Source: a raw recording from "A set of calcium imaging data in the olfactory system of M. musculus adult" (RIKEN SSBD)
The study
In vivo two-photon GCaMP imaging of sensory neurons, their axon terminals in glomeruli, and mitral/tufted cells, comparing activity during nasal airflow (natural breathing, artificial sniffing or continuous flow) and during odors at several dilutions.

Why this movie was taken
One trial of a series pairing acetophenone 1:100 or guaiacol 1:1000 with periodic or continuous airflow; this one is captioned acetophenone, periodic (one artificial sniff per 0.6 s). Odor, dilution, airflow and target (mitral/tufted dendrites in glomeruli) are inferred, and the GCaMP variant is not recorded. Both panels show the same 509 x 24 µm strip, 0.66 µm per pixel before 3x enlargement. Top: fluorescence, gray, lightly smoothed. Bottom: dF/F against the mean of 47-52 s, 4 µm blur: black no change, red +30%, yellow +80%, white +150% or more, blue -25%, cyan -50%. 207 frames, 0.106 s apart, each the mean of 3 scans, cover 47.0-68.8 s of a 76 s recording. Odor times are not recorded; onset near 54 s is inferred from sampled trials of the series, and the end is unknown. No breathing trace, motion or bleaching correction; the detector offset is not subtracted. Single structures are not labelled.

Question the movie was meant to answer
Does fluorescence along the strip change with periodic airflow or around the inferred odor time, and if so where, when and in which direction?

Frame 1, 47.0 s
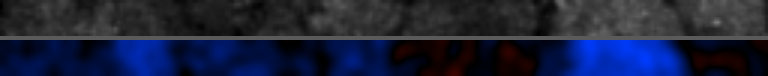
The strip most likely crosses several glomeruli of the mouse olfactory bulb, where mitral and tufted cells spread their apical dendritic tufts. In each glomerulus, axons of sensory neurons sharing one odorant receptor release glutamate onto these tufts, while periglomerular and short-axon cells adjust the input through inhibition. Calcium enters the tufts during synaptic excitation and spiking, so GCaMP gives a slow, pooled report of activity across sister cells. In other work, airflow alone can drive some glomeruli, partly because olfactory sensory neurons respond to mechanical pressure. This trial asks how such airflow-paced activity, one artificial sniff per 0.6 s, behaves when an odor, inferred to be acetophenone, arrives near 54 s.

The tissue is now in its pre-odor state, and its glomeruli are not uniformly at rest. Labelled neuropil forms patches tens of micrometers wide, separated by dim gaps that are probably unlabelled cell bodies or vessels. One bright, roughly 80 µm domain, probably a single glomerulus, sits clearly below its own 47–52 s mean, as does a smaller domain far from it, more weakly; the tissue between includes areas near or slightly above baseline. Those two groups of tufts are probably in a calcium trough between bursts, but one frame cannot show whether sniffing sets that rhythm.

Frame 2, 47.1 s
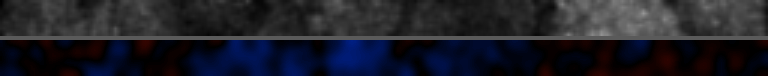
Tufts in the bright glomerulus have probably just taken up calcium in a new burst of excitation. Within one 0.1 s step the whole domain brightens, going from about a fifth below its 47-52 s mean to about that mean. So steep a rise fits glutamate release from sensory axons driving many sister dendrites together, with calcium entering through NMDA receptors and voltage-gated channels; GCaMP usually rises faster than it decays. The smaller, distant domain also climbs back to its mean, by a smaller amount.

The tissue between them largely does not join this rise: one domain there stays modestly below baseline, and the stretch that was slightly above has slipped slightly below. Glomeruli may therefore be active at different phases, as other work has found across sniff cycles, although these weaker shifts are close to noise. Slight movement in depth could also contribute, and one rise cannot yet show the 0.6 s rhythm.

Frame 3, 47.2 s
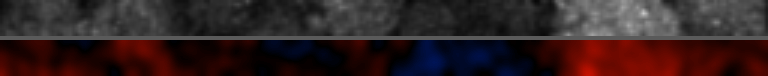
Calcium is still climbing in the bright glomerulus. Its tufts have gone from about their mean to roughly 15% above it, so the upswing has lasted two 0.1 s steps. A rise this long probably combines continuing glutamate input, recurrent excitation among sister tufts and the sensor's own lag. The smaller, distant domain rises too, as does the tissue flanking the bright glomerulus, less strongly.

Part of the intervening tissue, which seemed left out a moment ago, now joins: a patch of tufts about 45 µm wide that was clearly below its mean has recovered to about baseline or slightly above. The dim stretch between this patch and the bright glomerulus stays below its mean. This suggests a broadly shared drive reaching glomeruli with different delays and strengths, as one inhalation might produce. Tissue movement in depth could also brighten much of the strip together, though the stretch still below its mean argues against a uniform shift.

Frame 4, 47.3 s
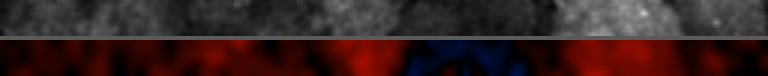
A second glomerulus now reaches its peak, a step behind the bright one. In the roughly 45 µm patch that had only just recovered to baseline, the tufts take up calcium together and reach about 15% above their mean. The bright glomerulus climbs no further, so calcium entry there is probably close to balanced by extrusion and buffering, perhaps as sensory input fades or periglomerular inhibition builds. The smaller, distant domain has already slipped back toward its mean, while the tissue between it and the patch moves from about baseline to modestly above.

Glomeruli thus seem to rise in sequence, within about one 0.1 s step of each other. Different receptor sensitivities to airflow, or different mixes of early tufted and later mitral cells, could produce such delays; in anesthetized mice mitral cells depolarize later after inhalation than tufted cells (PMC7378796). The dim stretch beside the bright glomerulus still stays weakly below its mean. These opposing changes make a uniform depth shift less likely, but local movement remains possible.

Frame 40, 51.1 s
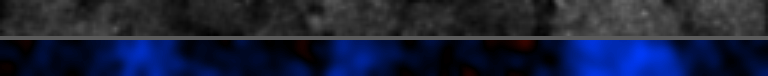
The tufts have kept cycling before the inferred odor onset, and they have now reached another calcium trough. The bright glomerulus is about 20% below its mean, with the distant domain and the 45 µm patch about 10-13% below theirs. Since the 47.0 s trough it has completed seven cycles of about 0.6 s each, the expected spacing of the artificial sniffs, so airflow very probably paces it. The same glomeruli swing most, with no clear shift in overall level.

The bright glomerulus fell from about 15% above its mean in roughly 0.2 s, about as fast as it rose. Glutamate input has probably lapsed, perhaps helped by periglomerular inhibition, letting extrusion clear calcium. Such a fast fall needs a quick GCaMP variant.

The patch declined later than the other two, supporting a delay, and its peak was weaker than at 47.3 s, so its drive varies from sniff to sniff. The dim stretch beside the bright glomerulus barely changes, so the drive remains glomerulus-specific.

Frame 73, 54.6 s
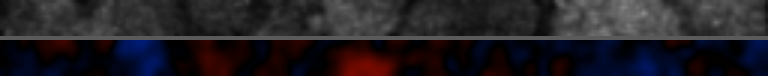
The tufts are still cycling at about 0.6 s around the inferred odor onset, with no clear sustained odor response. Over the latest upswing, the bright glomerulus rises from about its mean to roughly 15% above it, holds for two 0.1 s steps, then drops slightly below. The distant domain rises with it but falls earlier and is now below its mean, while the 45 µm patch stays low and then rises, mostly along one side, to about 7% above its mean overall as the bright glomerulus falls.

The patch thus peaks late again, as at 47.3 s. Later sensory input, or tufts with slower recruitment, probably delays it. Opposite movements argue against a uniform depth shift, though the bright glomerulus's one-step fall is fast for GCaMP decay.

The patch's rise is no larger than its earlier airflow peaks, so it need not be odor-driven. The odor may not yet have arrived, or these glomeruli may be weakly tuned to it.

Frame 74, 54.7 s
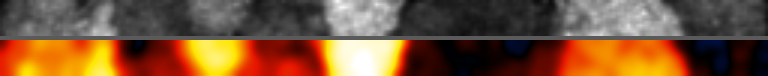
The odor has very probably reached the epithelium, because tufts in several glomeruli take up far more calcium in this one 0.1 s step than in any earlier airflow cycle shown. The roughly 45 µm patch leaps from less than 10% to about 140% above its mean, passing the display's 150% at its core. A smaller patch nearby reaches about 90%, the glomerulus at the strip's far end about 50-80%, and the bright glomerulus about 55%, although it had just been falling.

Receptor-matched sensory axons are probably firing together, and the resulting glutamate recruits sister tufts through NMDA receptors and voltage-gated calcium channels. The signal stops sharply at glomerular edges. The distant domain and the domain between the two patches rise only to about 15-20% above their means, and the dim stretch barely changes, which argues for receptor tuning and against motion.

The suggestion of weak tuning no longer holds, and the patch's rise at 54.6 s may have been the response's leading edge. Whether the calcium persists or follows sniffs is still open.

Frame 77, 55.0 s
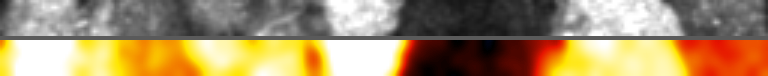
The odor response is spreading to more glomeruli in steps, each with its own delay. By 54.8 s, calcium reaches 150% or more above the mean at the core of the far-end glomerulus and in part of the smaller patch, and about 120% in the bright glomerulus. The distant domain jumps to roughly 80%, and the domain between the two patches to about 90% and then 110%, so their low levels at 54.7 s reflected delay rather than lack of tuning.

The tissue beyond the bright glomerulus stays near its mean through 54.9 s, then rises to about 40% above it in one step. Its whole width rises together, which fits a separate, later sensory input, perhaps through less sensitive receptors, better than slow spillover from its neighbour. The dim stretch still barely responds.

The distant domain and smaller patch are already declining, perhaps through fading input or periglomerular inhibition, while the bright glomerulus holds its level. The 45 µm patch exceeds the display range. Half a sniff cycle cannot yet show whether these plateaus outlast a sniff.

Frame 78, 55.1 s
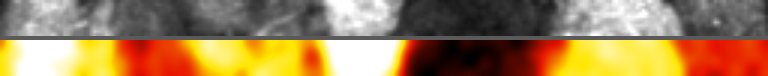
Tufts across the strip are now losing calcium, but at very different rates, so the first odor burst is ending glomerulus by glomerulus. The distant domain falls fastest, roughly halving from about 60% to 35% above its mean in one 0.1 s step, although it had joined late. Its glutamate input has probably dropped below the rate of calcium extrusion, perhaps helped by periglomerular inhibition. Such a fall is quick for GCaMP, but the strip shows no sideways shift large enough to explain it.

The bright glomerulus slips from about 120% to 100%, ending its plateau, and the domain between the two patches, where a fine dendrite-like process now stands out, falls from about 110% to 80%. The tissue beyond the bright glomerulus stops rising and eases slightly. The far-end glomerulus shrinks at its margins but stays above 150% at its core, as does the 45 µm patch, whose raw fluorescence has begun to dim beneath the display limit. Stronger or longer sensory input probably sustains these two. The next inhalation should show whether the others recover.

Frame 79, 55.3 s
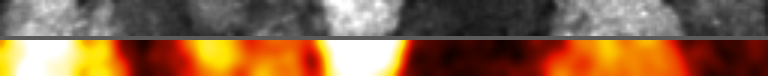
Calcium clearance now dominates across most glomeruli, and the late-recruited tissue beyond the bright glomerulus has almost finished its response. Within one 0.1 s step its tufts drop from about 35% above their mean to roughly 10%, and the distant domain falls to about 15%. Both joined late yet recovered first, so delay did not lengthen their responses. Weak, brief sensory input, probably curtailed by periglomerular inhibition, would explain this.

The bright glomerulus, which had eased only slightly, now falls from about 100% to 55%, the domain between the patches from about 80% to 50%, and the smaller patch also weakens. The 45 µm patch still exceeds the display range, but its raw fluorescence has dimmed, so its tufts are losing calcium too. The far-end glomerulus keeps its core above 150%, with its margins shrinking slightly.

These falls are fast for GCaMP, but the dim stretch does not fall with them, which argues against motion. About one sniff period has passed since the first large rise, with no second burst yet.

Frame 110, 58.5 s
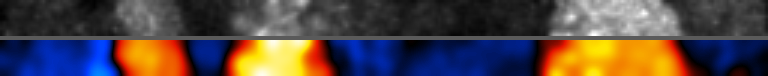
The odor response has split into two opposite states. Since 55.3 s, three glomeruli have fired a new burst with every 0.6 s sniff, while the most strongly excited ones, the far-end one and the 45 µm patch, poured out their calcium over about two seconds and crossed below their pre-odor mean near 57.1 s. Through the present cycle those two sit about 10-20% below it, as does the smaller patch. The far-end glomerulus has nearly lost its rhythm; the two patches still pulse weakly. Sensory adaptation, periglomerular inhibition or silencing of over-depolarized sensory neurons could do this.

The bright glomerulus jumps from about 10% below its mean to about 60% above in one 0.1 s step, but its bursts have shrunk from about 130% at 55.5 s. The domain between the patches climbs from about 35% to 105% with it, never returning to baseline and barely weakening. The distant domain joins one step later, from near its mean to about 55-60%, keeping its odor-period delay. Sniff-paced odor input is thus probably still arriving. Such selective changes argue against general bleaching or a uniform depth shift.

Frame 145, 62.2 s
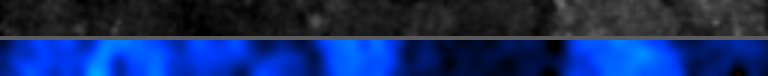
The odor-driven bursting has stopped, and the glomeruli have not all returned to their pre-odor state. The bright, distant and middle domains kept bursting with each sniff until a last burst at about 60.4 s, the tenth, then all fell together over roughly half a second. So abrupt and shared an end most simply means that the odor was withdrawn after about 6 s, rather than that each glomerulus adapted at its own pace.

The bright glomerulus first sank to about 35% below its mean, deeper than any pre-odor trough, and barely pulsed with the next sniff. Its rhythm is now back: its tufts fall from about 15% above their mean to nearly 30% below within 0.3 s, so airflow-paced input still reaches it without the odor drive. The distant and middle domains sit roughly 27% and 15% below their means with almost no pulsing. The 45 µm patch and far-end glomerulus stayed about 30% and 20% below theirs throughout, so odor withdrawal did not release them. Lingering inhibition or depressed sensory neurons could hold calcium low.

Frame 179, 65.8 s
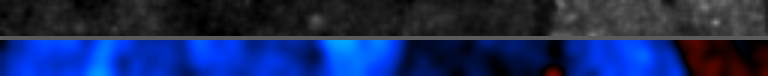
Only the bright glomerulus is being strongly driven, and its airflow pulses have outgrown their pre-odor size. Its peaks climbed from about 20% above the mean at 62.5 s to 45% at 64.3-64.9 s, against about 17% before the odor. At 65.5 s its tufts reach nearly 40%, then lose calcium over 0.3 s to just over 20% below, close to the pre-odor trough. Growth over several sniffs after odor bursting stopped looks like a rebound, perhaps as inhibition lifts or sensory neurons regain sensitivity.

The 45 µm patch stays about 30% below its mean through the same fall, and the far-end glomerulus about 20% below, both without visible rhythm. They have been continuously low since about 57 s, nearly 9 s. A neighbour pulsing above its old range, and the dim stretch back near its mean, argue against general bleaching and favor slow adaptation or lingering inhibition. Recovery has begun elsewhere: the distant domain has crept from about 27% to 18% below its mean, and the domain between the patches pulses weakly again. The tissue beyond the bright glomerulus edges just above its mean as its neighbour falls, consistent with its later timing.

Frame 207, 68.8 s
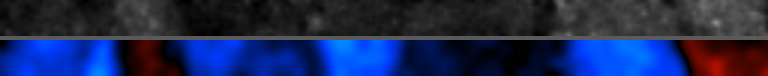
The airflow-paced rhythm persists to the end of the movie, and recovery remains uneven. The bright glomerulus goes from about 20% above its mean at 68.5 s to nearly 30% below it in 0.3 s, so sensory input still reaches its tufts in brief bursts, but its peaks have shrunk from nearly 40% at 65.5 s back toward their pre-odor size. As it empties, the tissue beyond it rises to roughly 10%, more clearly than at 65.8 s. The distant domain has climbed over these three seconds from about 18% below its mean to slightly above it, with small fluctuations, so its input or excitability is returning gradually. Opposite movements again argue against a uniform depth shift.

The 45 µm patch stays nearly 30% below its mean, and the far-end glomerulus about 20% below with little pulsing, extending their suppression to more than 11 s. Their pre-odor troughs were only about 10% below the mean, so losing airflow peaks cannot explain the whole deficit; calcium that was present between sniffs has gone too. Adaptation and lingering inhibition cannot be separated here, but bleaching alone would not spare the neighbours.

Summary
Sensory axons carrying one receptor type drive the sister mitral/tufted tufts of a glomerulus through glutamate, while local inhibitory cells shape that input. From 47.0 to about 54.5 s, the tufts cycled modestly around their mean every 0.6 s, with different glomeruli peaking at slightly different moments. At 54.6-54.7 s, calcium surged in several glomeruli. By 55.0 s it exceeded 150% above the mean in the 45 µm patch and the core of the far-end glomerulus, while the distant domain, the domain between the patches and the tissue beyond the bright glomerulus joined later.

The kymograph line, between the far-end glomerulus and the distant domain, shows one burst of about 1.2 s, longer than one sniff. It then falls below its mean by about 56.2 s and stays there with little rhythm. By 57-58.5 s the most excited glomeruli were suppressed, while the bright, middle and distant domains burst strongly with each sniff. These bursts stopped together after about 60.5 s, ten sniffs after onset, probably when the odor ended. The bright glomerulus then dipped, rebounded to larger airflow pulses than before the odor, and kept cycling to 68.8 s; the distant domain recovered slowly.

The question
The movie answers this well for fluorescence, less well for cause. Before the odor, fluorescence rises and falls in most domains with a period of 0.60 s, by about ±18% in the bright glomerulus (47.0 and 47.3 s). The same strip under continuous airflow lacks this rhythm, so periodic airflow very probably drives it. Around the inferred odor time there is a large increase across most of the strip from 54.6-54.7 s (55.0 s), sparing the dim stretch. Direction then diverges. At 58.5 s the distant domain, middle domain and bright glomerulus are raised, but the 45 µm patch and far-end glomerulus are lowered, still so at 68.8 s. A second acetophenone trial repeats this pattern, and guaiacol excites a different set, largely leaving out the distant, middle and bright domains, so an odor cause is well supported. There is still no recorded odor time or blank trial, and the uncorrected detector offset makes percentages approximate.

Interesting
1. Two of the most strongly excited glomeruli become the most persistently suppressed, already during the odor. In guaiacol trials the same two keep pulsing until the odor period ends and only then sink, so the early silence depends on the odor or its strength. Overdriven sensory neurons are one candidate: they can be silenced by depolarization when cAMP buffering is lost (PMC7198493), and habituation after long odor exposure has been traced to reduced peripheral input (PMC4585128). Inhibition is the other: in mitral/tufted glomeruli stronger excitation comes with stronger suppression elsewhere (PMC11908152). I am confident of the pattern but unsure of the cause. Bleaching is unlikely to explain it, because other domains end near or above baseline. Imaging sensory axons, blocking GABA-B receptors and a dilution series would help.

2. Odor changes relative timing. Before it, the distant domain rises with the bright glomerulus and the 45 µm patch trails by about 0.07 s; during it, the distant domain trails by about 0.1 s and the tissue beyond the bright glomerulus by about 0.16 s. Receptor sensitivity or the tufted/mitral mix could set this. Confidence is moderate, because one frame is a sixth of a sniff. Faster imaging with a sniff trigger, dilution series and cell-type-specific GCaMP would test it.

3. The strip beside the distant domain, excited at first, is deeply below its mean while that domain is active at 58.5 s. Lateral inhibition from its neighbour is a weak explanation, because the strip stays as low after the neighbour stops bursting at about 60.5 s. It more likely follows the same burst-then-silence course as the far-end glomerulus, though it need not belong to it: with guaiacol it returns to near baseline while the far-end glomerulus ends suppressed. Confidence is moderate. Mapping glomerular borders and silencing short-axon cells would settle this.

